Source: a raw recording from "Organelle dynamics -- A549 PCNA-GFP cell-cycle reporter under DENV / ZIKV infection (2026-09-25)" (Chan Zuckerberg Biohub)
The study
Live A549 human lung adenocarcinoma cells, endogenously tagged with PCNA-GFP (a cell-cycle reporter that marks replication foci in S phase), were filmed uninfected (well C2), with Dengue virus (C3) or with Zika virus (C4), both at MOI 5; 33 fields per condition, 70,000 cells seeded per well.

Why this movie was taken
It is one of the Zika virus fields in a systematic collection made to compare cells across the three conditions; nobody chose it for what it shows, and it may be uneventful. Left: PCNA fluorescence (white), an archive projection that may not span the cells' whole depth, reduced in size, gamma 0.55; the brightest parts can saturate. Right: label-free phase of the same field, one plane. No channel reports which cells are infected. There are 91 frames, 30 min apart, from 3 h to 48 h after infection; 0.227 µm per pixel. Contrast is fixed across the listed movies, with no correction for bleaching, drift or focus. Fields of one well can overlap, so they are not independent replicates.

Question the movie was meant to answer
Under Zika virus at MOI 5, what happens over time to the PCNA signal, cell division, and the shape, number and survival of the cells, and does it differ from uninfected or Dengue virus wells?

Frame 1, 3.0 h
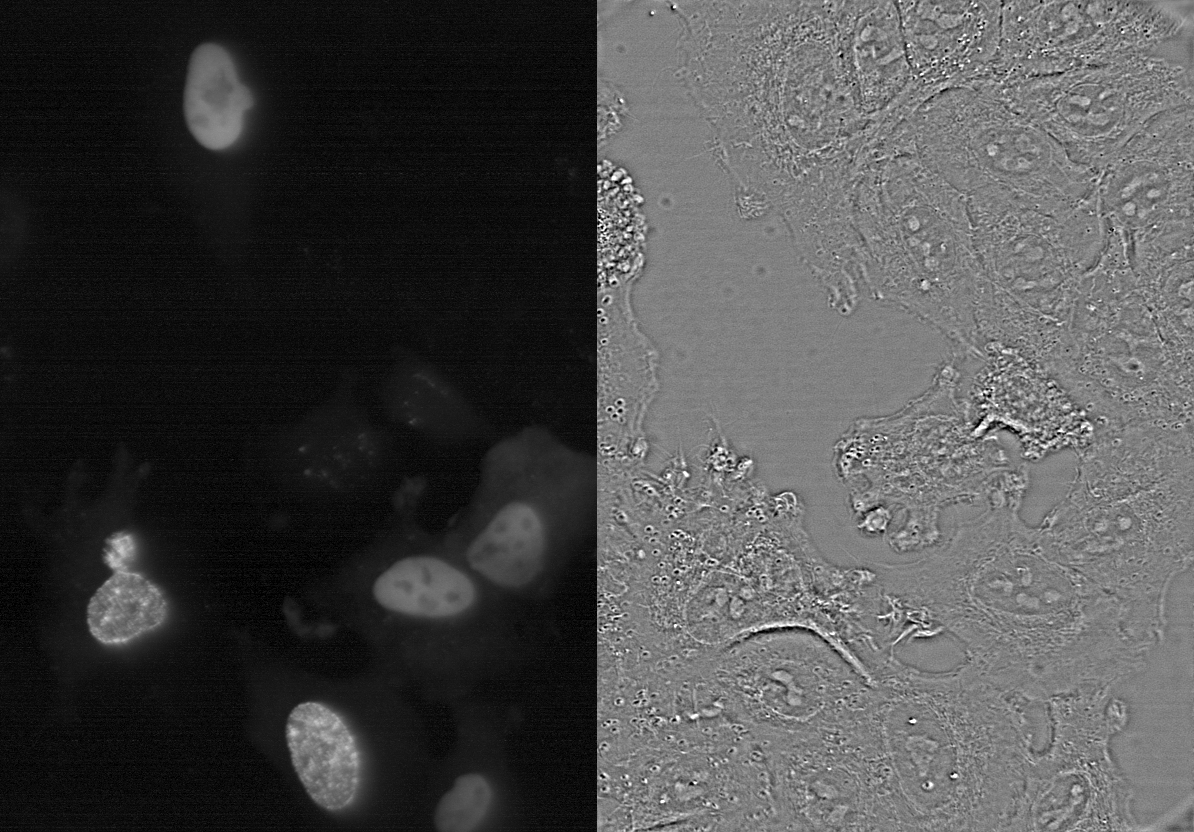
A549 cells are spreading, migrating epithelial cancer cells, and here they form a loose sheet around open substrate. PCNA is the sliding clamp that holds DNA polymerase on its template. It is diffuse in the nucleus in G1 and G2, gathers at replication sites in S phase, and disperses through the cell at mitosis. Zika virus replicates its RNA on remodelled ER membranes in the cytoplasm. The experiment asks whether infection disturbs host DNA replication, division or survival.

At 3 h, different cells are at different cycle stages. Two nuclei carry granular PCNA across most of their area, as expected in S phase; one has a smaller PCNA-rich lobe beside it, possibly a bud or micronucleus, a common sign of unstable cancer genomes. The other bright nuclei hold smooth PCNA that leaves the nucleoli dark, so they are in G1 or G2, which one frame cannot separate. Phase shows many more nucleated cells than PCNA-positive ones, so probably only some carry a well-expressed tag. Faint cytoplasmic puncta in two cells are probably autofluorescent vesicles, not replication foci.

Most cells are flat, with clear nucleoli. A few are granular and only partly spread, including a vesicle-rich mass on the gap's far edge; they could be respreading, moving or stressed, and one frame cannot say which.

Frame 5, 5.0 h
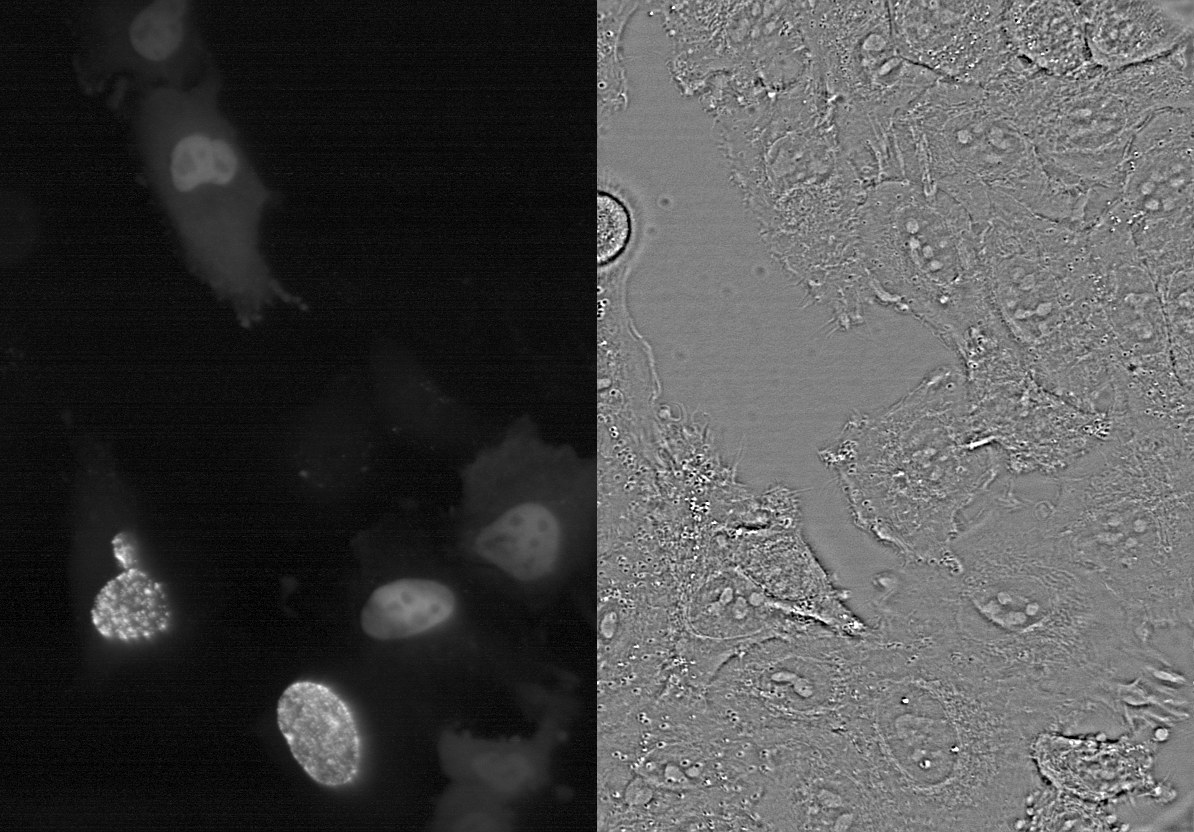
The cell cycle is still running normally 5 h into exposure. The cell at the gap's upper margin was in G2: by 3.5 h it had rounded up, its PCNA spread through the whole cell after nuclear envelope breakdown, with a darker band where the metaphase chromosomes probably exclude it. By 4.0 h two daughters were blebbing and respreading, and by 5.0 h their re-formed nuclei have regained much PCNA, though some stays cytoplasmic, probably because re-import is incomplete in early G1. A second PCNA-positive cell, near the lower margin, did the same half an hour later: it was a sphere with a faint dark band at 4.0 h, two abutting daughters at 4.5 h, and at 5.0 h both daughters have nuclei that are refilling with PCNA. A cell without detectable PCNA left two daughters by 4.5 h.

The S-phase nucleus with the lobe now has fewer, coarser foci, consistent with progress toward late S; the lobe also carries foci, so it probably replicates too. The other S-phase nucleus stays finely granular.

The granular central cells have flattened, so they were probably respreading, perhaps after division.

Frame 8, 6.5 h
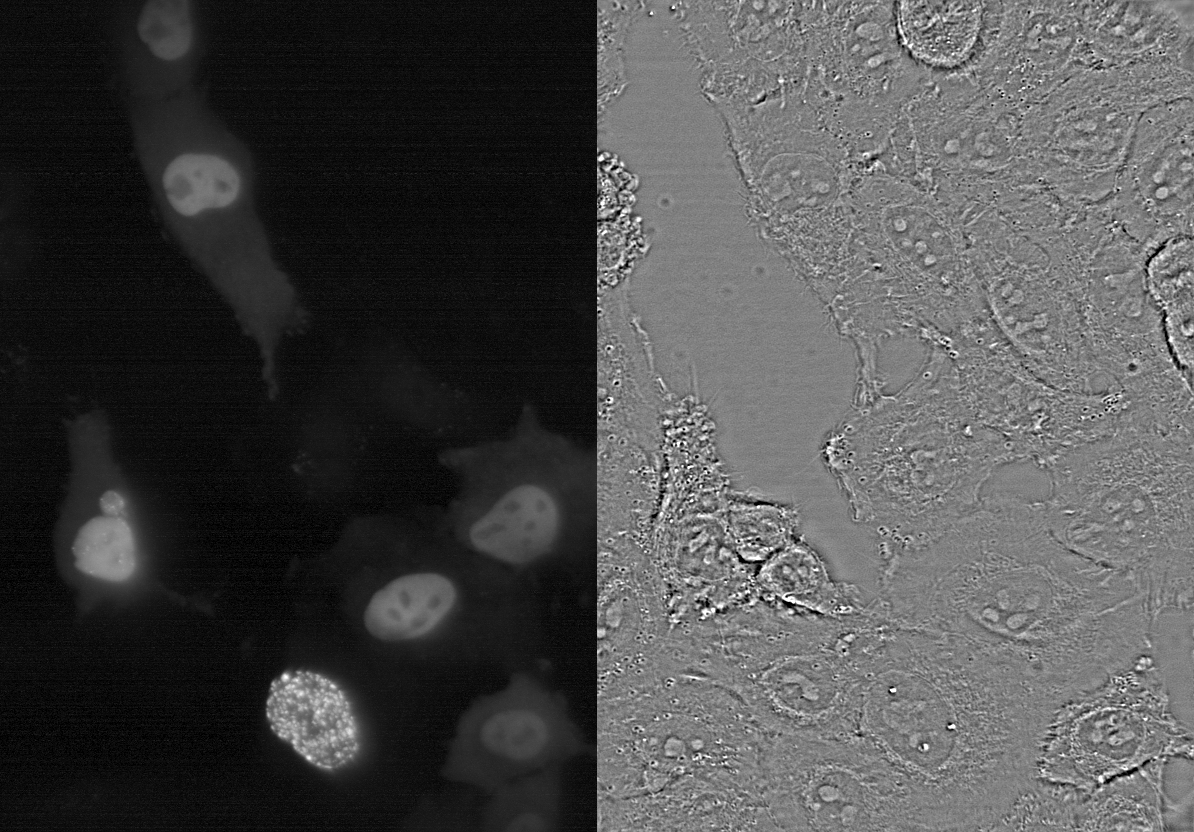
The nucleus with the lobe finished replicating its DNA. At 5.5 h its PCNA sat in a few coarse foci over a dark nucleoplasm, the late-S pattern of heterochromatin replication. By 6.0 h most PCNA was diffuse, with only small residual spots, so the cell has probably entered G2. Clamps are unloaded as replication finishes (in other human cells, largely by the ATAD5 complex, PMC7229844), and the enlarged soluble pool probably explains why its cytoplasm is now visible. The lobe dimmed but still holds granules at 6.5 h, so it lags behind the main nucleus.

The other S-phase nucleus shifted from fine grains to discrete, brighter foci, consistent with progress toward mid-to-late S.

Division continues too: beside the lobed cell, a cell without detectable PCNA rounded at 5.5 h and left two daughters by 6.0 h. Two more cells have rounded by 6.5 h, probably for mitosis. The cell at the gap's far edge was a smooth sphere at 5.0 to 5.5 h and two lobes with a dark cleft between them at 6.0 h, so it probably divided; its granular texture at 6.5 h resembles the vesicle-rich mass there at 3.0 h. The cycle shows no clear viral block yet.

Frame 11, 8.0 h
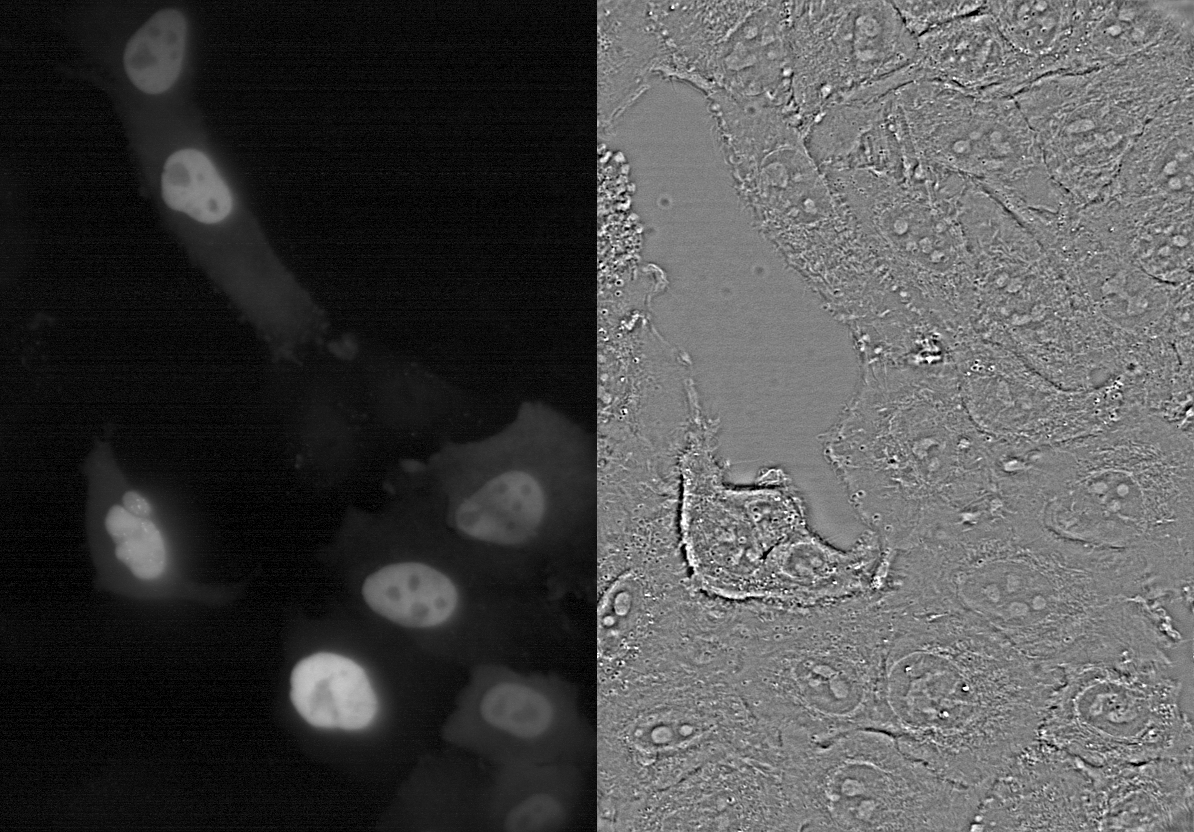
The second S-phase cell finished replicating its DNA. Its PCNA went from dense foci across the nucleus at 6.5 h to a few coarse foci, many at the nuclear rim, at 7.0 h, then became smooth by 7.5 h and stayed so. Rim and coarse foci fit late-replicating heterochromatin, and the quick dispersal fits clamp unloading on entry to G2. Both tracked S-phase cells have now completed S, so these two show no visible replication block, though whether either is infected is unknown.

The lobe still holds granules at 8.0 h while the main nucleus is nearly smooth. It may replicate late or inefficiently, as micronuclei often do in other cells. The main nucleus has also become indented, perhaps deformed as its cell contracts.

The two rounded cells flattened again, probably after dividing. The vesicle-rich cells at the gap's far edge have not yet flattened, but that edge was equally granular before its cell rounded, so this is not a sign of death. Elsewhere, spreading cells closed two small openings in the sheet.

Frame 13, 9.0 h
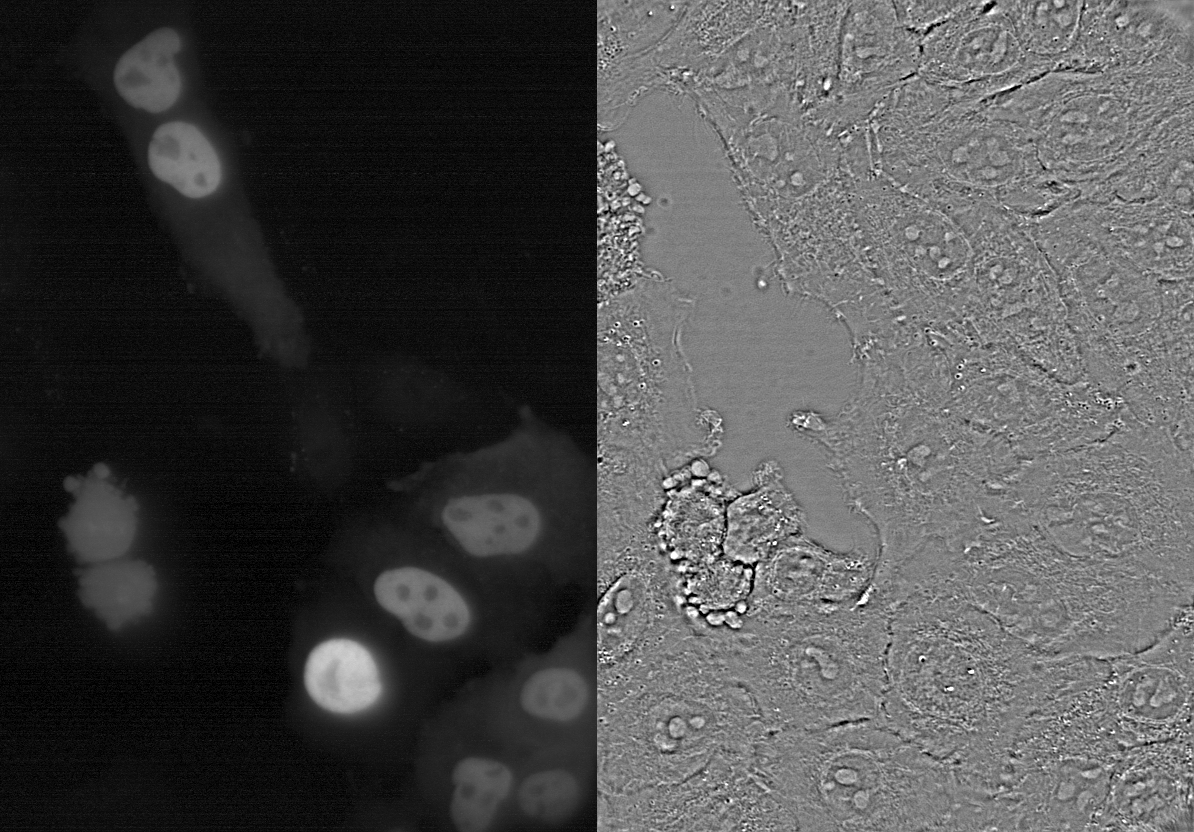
The lobed cell has entered mitosis and split in two. It had pulled in its edges at 8.0 h and was a sphere with PCNA spread throughout by 8.5 h, so its nuclear envelope had broken down. By 9.0 h it has become two blebbing daughters, neither yet showing clear nuclear PCNA. Blebbing is common as actomyosin tension relaxes around cytokinesis in other cells. Its contraction and indented nucleus at 8.0 h now look like pre-mitotic retraction. About 2.5 h separated the loss of main-nucleus foci from rounding, so this cell shows no visible G2 block. The lobe still held granules at 8.0 h, so its DNA may have entered mitosis under-replicated; no lobe can be made out now.

The other former S-phase nucleus has become rounder, its PCNA-free nucleolar area less distinct, perhaps nearing prophase. The remaining PCNA-positive nuclei stay smooth, with no new S-phase foci; among them, a cleft nucleus crawled in across the lower margin at 8.5 h. The vesicle-rich cells at the gap's far edge are unchanged.

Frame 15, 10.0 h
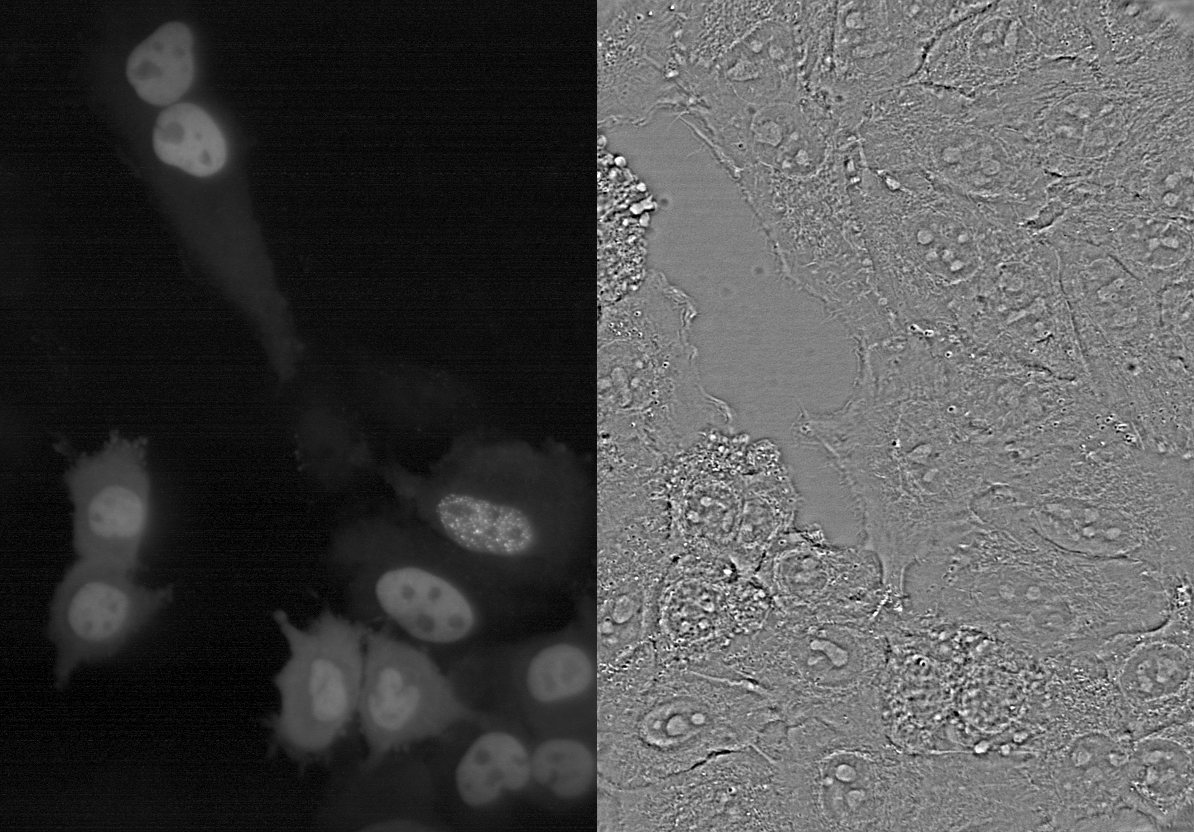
The second tracked S-phase cell has now divided, and another cell has begun replicating its DNA. At 9.0 h the first cell still held bright, smooth PCNA inside a rounded nucleus, which now fits prophase. By 9.5 h its envelope had broken down, PCNA filled an hourglass-shaped cell, and darker zones in each half probably marked the separating chromosomes. By 10.0 h two daughters are respreading, their irregular nuclei only partly refilled with PCNA. It reached division about 2 h after losing its foci, so neither tracked cell shows a visible G2 or mitotic block.

The neighbouring nucleus, smooth through 9.5 h, now carries many foci outside its nucleoli. This most likely marks S-phase entry, which would place it in G1 until now, though damage-related PCNA loading cannot be excluded.

The lobed cell's daughters re-formed PCNA-positive nuclei by 9.5 h, but much PCNA remains cytoplasmic; no separate micronucleus is evident. The vesicle-rich cells at the gap's far edge stay attached and unchanged.

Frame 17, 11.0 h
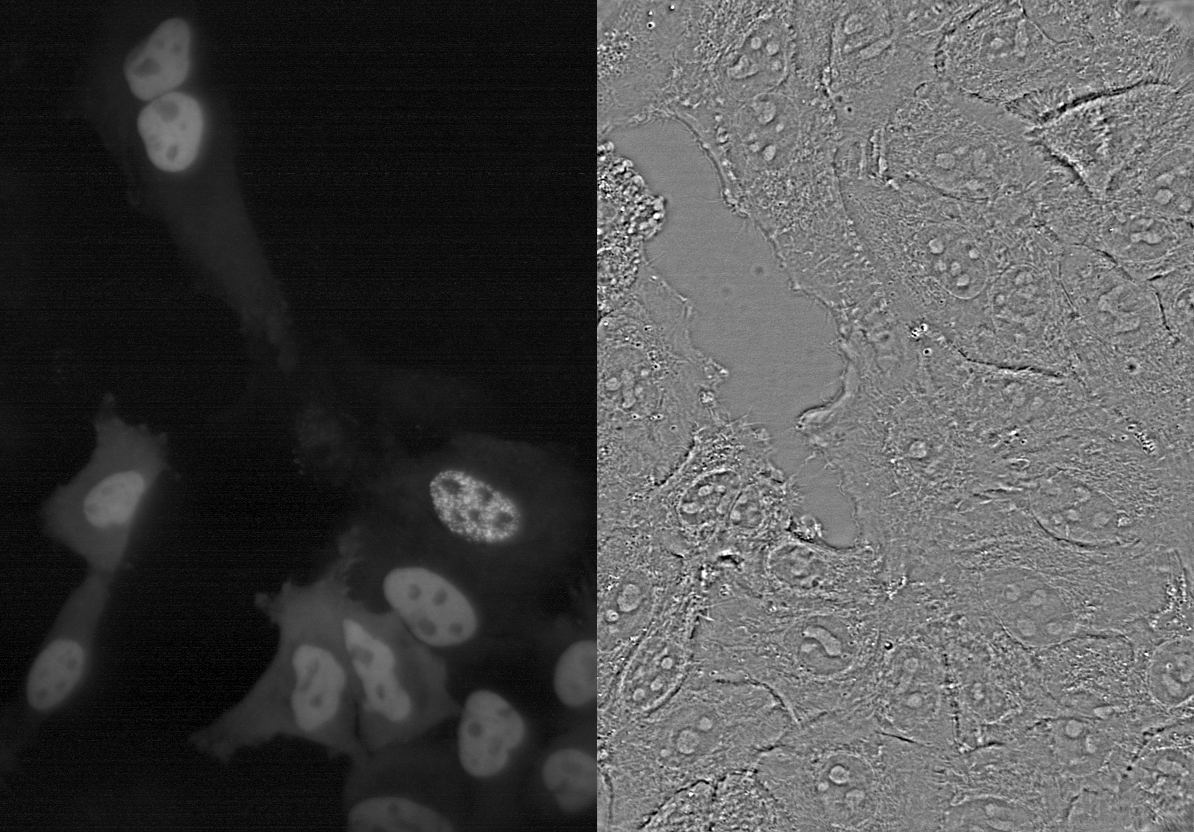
Both recent divisions are now moving into early G1, and the replicating cell is deeper into S phase. The second tracked cell's daughters flattened by 10.5 h, losing their granular phase texture and extending protrusions, as adhesions are probably rebuilt. Their nuclei are larger and sharper by 11.0 h, with PCNA-free areas where nucleoli are probably reassembling. PCNA still fills their cytoplasm, so nuclear import or early-G1 expression balance has not yet restored strong nuclear enrichment. The lobed cell's daughters are crawling apart, joined in projection only by a narrow neck; whether that is a remaining midbody bridge cannot be told.

The neighbouring nucleus has kept its foci for an hour and gained more and brighter ones, which supports ongoing S phase over brief damage-related loading.

Another cell, without detectable PCNA, rounded on retraction fibres at 10.5 h and is two granular daughters by 11.0 h. Division therefore continues.

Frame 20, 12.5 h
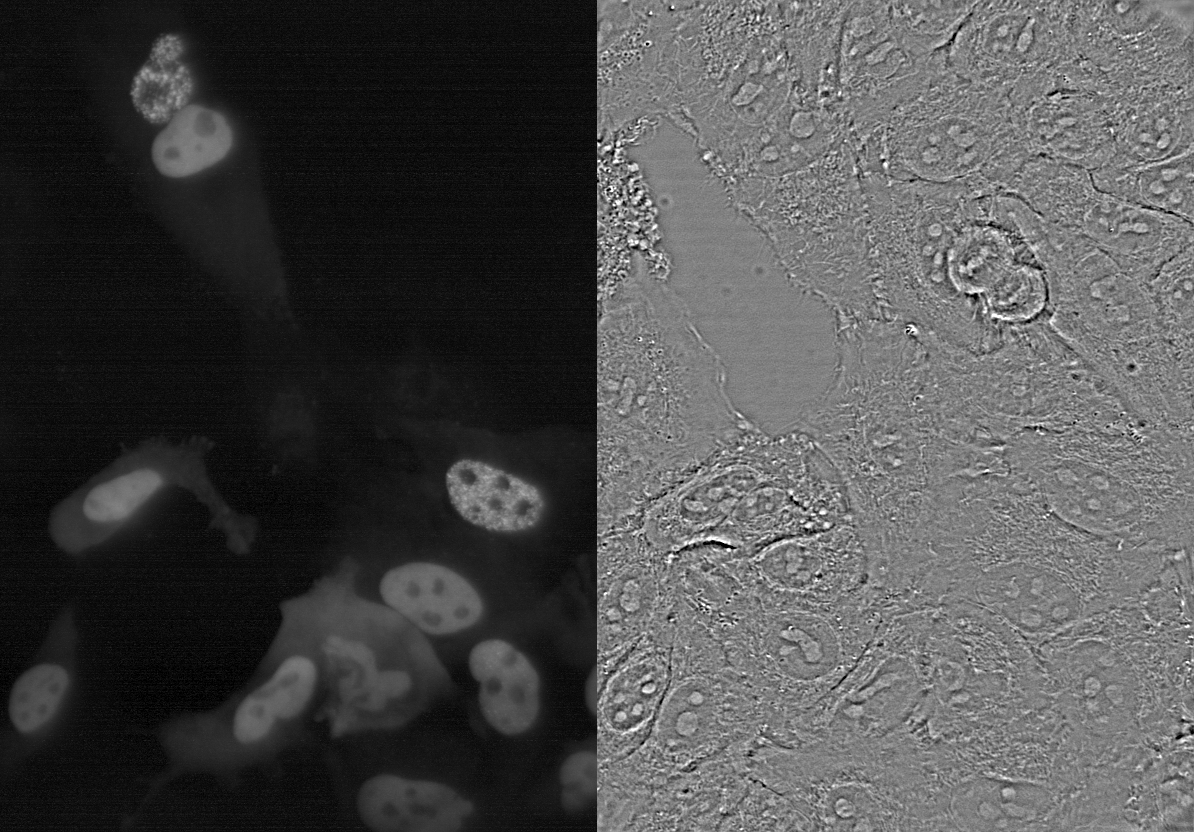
One of the two sister nuclei at the gap's upper margin, probably born at the 4.0 h division, has entered S phase. Its PCNA was smooth through 12.0 h and by 12.5 h sits in many foci, including in a pinched-off-looking lobe, while its sister stays smooth. That suggests a G1 of about 8 h, with sisters timing S entry independently. The first replicating nucleus now has finer, more evenly spread foci, so it is still in S after at least 2.5 h.

The second tracked cell's daughters are diverging. One nucleus became folded and lost contrast with its cytoplasm by 11.5 h, and stayed so. Mechanical deformation or a leaky nuclear envelope could explain this; the other nucleus is cleft but still enriched. The lobed cell's daughters separated by 12.0 h.

A cell without detectable PCNA is rounded and two-lobed at 12.5 h, probably in cytokinesis, and spreading cells closed the gap's lower pocket. The cycle still shows no general block.

